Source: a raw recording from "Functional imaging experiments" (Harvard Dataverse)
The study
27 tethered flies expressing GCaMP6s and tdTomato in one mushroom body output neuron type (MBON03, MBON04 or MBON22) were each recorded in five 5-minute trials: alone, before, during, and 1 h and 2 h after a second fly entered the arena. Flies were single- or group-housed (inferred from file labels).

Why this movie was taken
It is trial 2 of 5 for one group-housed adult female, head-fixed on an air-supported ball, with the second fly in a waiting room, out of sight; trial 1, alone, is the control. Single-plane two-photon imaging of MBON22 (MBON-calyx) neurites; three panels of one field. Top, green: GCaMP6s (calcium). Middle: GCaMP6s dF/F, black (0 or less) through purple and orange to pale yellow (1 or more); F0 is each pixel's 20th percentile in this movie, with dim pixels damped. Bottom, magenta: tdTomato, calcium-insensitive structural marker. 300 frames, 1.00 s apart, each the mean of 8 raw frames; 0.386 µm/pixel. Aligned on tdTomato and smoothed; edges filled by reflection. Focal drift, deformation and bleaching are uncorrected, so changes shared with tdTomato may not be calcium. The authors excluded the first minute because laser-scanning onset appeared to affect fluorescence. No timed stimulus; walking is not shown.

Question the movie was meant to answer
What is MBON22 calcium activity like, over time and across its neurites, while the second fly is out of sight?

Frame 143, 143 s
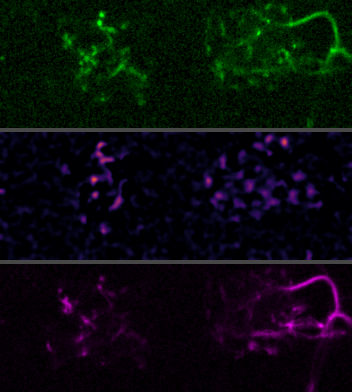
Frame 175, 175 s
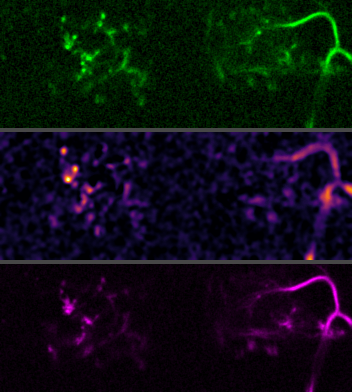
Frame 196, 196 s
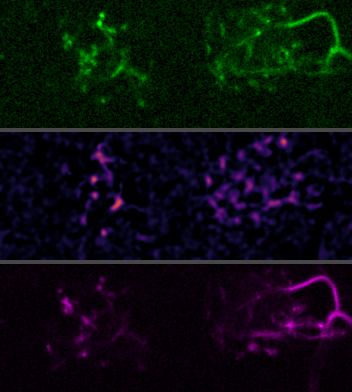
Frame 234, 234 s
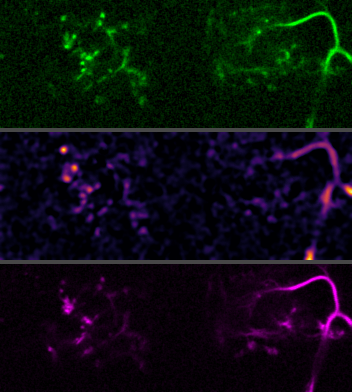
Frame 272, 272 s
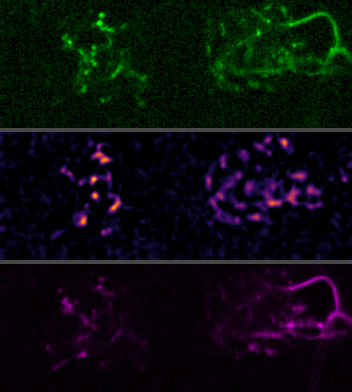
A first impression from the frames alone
MBON22 calcium sinks for about ten seconds across two neuropils, then recovers steeply without a timed stimulus. Seen: trunk and branch-point dF/F are almost absent at 206 s, while trunk tdTomato stays strong in the usual trunk view; by 214 s the trunk and branch point are coming back. The notes measured GCaMP6s relative to tdTomato at roughly half its usual level at 209 to 211 s, with recovery by 217 s, while the GCaMP-rich forked branch stayed level. Known: GCaMP6s decays over a second or so, so a ten-second ramp is not set by the sensor. Inference: a tonically active MBON gradually loses Kenyon cell drive or is increasingly inhibited (APL is one candidate), then is quickly re-driven. The slow fall and fast recovery could mark a change of internal or behavioural state. Background also darkens late in the lull, and slight refocusing could add to the drop.

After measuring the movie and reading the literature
One brain neuron's calcium sags, then rebounds, unprompted
In one fly, with no timed stimulus, calcium fell by about half over some ten seconds and recovered in about five in one set of labelled brain branches spanning two regions, while a second labelled set beside it stayed flat; a drop this deep was seen once in five recordings.

This is one fly, with no GFP control, no input-neuron imaging and no frame-matched walking. What happened can be shown; why cannot.

MBON22 (MBON-calyx, MB-CP1) has dendrites in calyx, pedunculus and lateral horn, so two clusters in one optical plane can belong to one cell. Cluster identities are inferred.

Seen: between frames 199 and 211, GCaMP6s relative to tdTomato falls to about 0.5 in branch point and clump and 0.6 in trunk, passing its usual level by 217. tdTomato stays at 0.98-1.01 in the full-brightness lull frames. Comparison with tdTomato-matched frames keeps the halving, as does local background subtraction or none. The nearby fork stays at 1.0. Averaging eight raw frames and smoothing could blur speed and mix neighbouring neurites, but cannot halve green alone in one arbor; the dF/F panel's percentile baseline was not used. A single plane can miss neurites, which depth matching addresses only within the movie.

The same pixels covary in 5 of 5 trials (r 0.78-0.94). Sustained lulls number three in five trials: this one and two shallower ones in 'during'. None is as deep; other trial minima are 0.63-0.77. The 11 s fall and 5 s rise belong to this event; derivative skew exceeds surrogates here only, in 1 of 5 trials. I favour the tail of ongoing fluctuation (0.7), but a distinct event is not excluded. Kenyon cell loss, APL inhibition and change of state are untested.

The more useful result is spatial. A second, GCaMP-rich set (fork, lower neurites, distal mesh) stays at 0.94-1.02 during the lull. In trial 4 the reverse happens: depth matched, this set falls to 0.65-0.77 in both clusters while branch and clump stay at 0.98-1.29. Fork-branch correlation is -0.31 to 0.18 over five trials. Measurements against a clean split: mesh and branch correlate at 0.23-0.41 in 4 of 5 trials, fork and clump at 0.26 in trial 5, the larger mesh ROI falls to 0.84-0.89 in the lull, and a bead beside the clump barely falls. Two labelled cells or two domains of one cell would fit; the movies cannot decide. Averaging the whole field would mix them.

The nearest paper opened, PMC6395010, reports slow spontaneous activity elsewhere in the fly brain. MBON22 and the two-arbor separation are what is left as new, with the source paper not found and several likely papers closed. Next: other MBON22 flies, treadmill alignment, and a z-stack to count labelled cells.

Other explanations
1. Focus or deformation artefact (0.03). For: focus shifts at frames 196-198 and 221-223 flank the lull. Against: tdTomato amplitude unchanged in the lull's full-brightness frames; depth matching gives the same halving; ratio and image match uncorrelated over each trial (r -0.06 to 0.14).
2. Background, detector or laser drift (0.02). For: dark level falls about 10%. Against: survives local or no subtraction; fork stays at 1.0.
3. Non-calcium GCaMP change such as pH (0.03). For: no GFP control. Against: confined to one arbor, with repeated rises and falls.
4. Special state-switch event with slow loss and fast re-drive (0.25). For: 4.4 SD deep, unique depth, 11 s fall against 5 s rise, derivative skew 0.60 (surrogate SD 0.24). Against: skew 0.09, 0.31, -0.04, 0.04 in the other trials; single event.
5. Kenyon cell loss or APL inhibition: untested.
6. Locomotion-linked change: plausible; behaviour clips are not frame-matched.

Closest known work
PMC6395010 (passages opened), nearest: near-whole-brain imaging in flies reports spontaneous slow voltage up/down switches in a nodulus and the protocerebral bridge, antennal lobe and lateral horn oscillations, and walking-locked dopamine neuron activity. Same: slow unprompted activity in the fly brain. Left as new: MBON22, calcium, one arbor across two clusters, with a neighbouring arbor fluctuating separately.
PMC4273437 (passages opened): MBON-calyx (MBON-22, MB-CP1), listed as one cell, dendrites in calyx, pedunculus and lateral horn. Anatomy only.
PMC7909955 (opened for MBON22): connectome mentions only.
PMC8741211 (opened): APL in calyx; MBON, MB-CP1 and spontaneous had no match.
PMC10225628 (abstract only): larval calyx MBONs and odour intensity.
Three recalled papers were not in the open collection and stay leads.

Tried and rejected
Focus, background, saturation and display-gamma explanations for the fall: rejected. Slow-fall/fast-rise as a general MBON22 signature: rejected, 0 of 4 other trials. Clump lagging branch: no lag at 1 s. Ratio tied to image displacement: near zero. Fork network unable to change: rejected by trial 4. My first wording, repeated dips to 0.63-0.67 in two other trials: narrowed, because those were minima of single frames; sustained lulls occur in 'during' only.

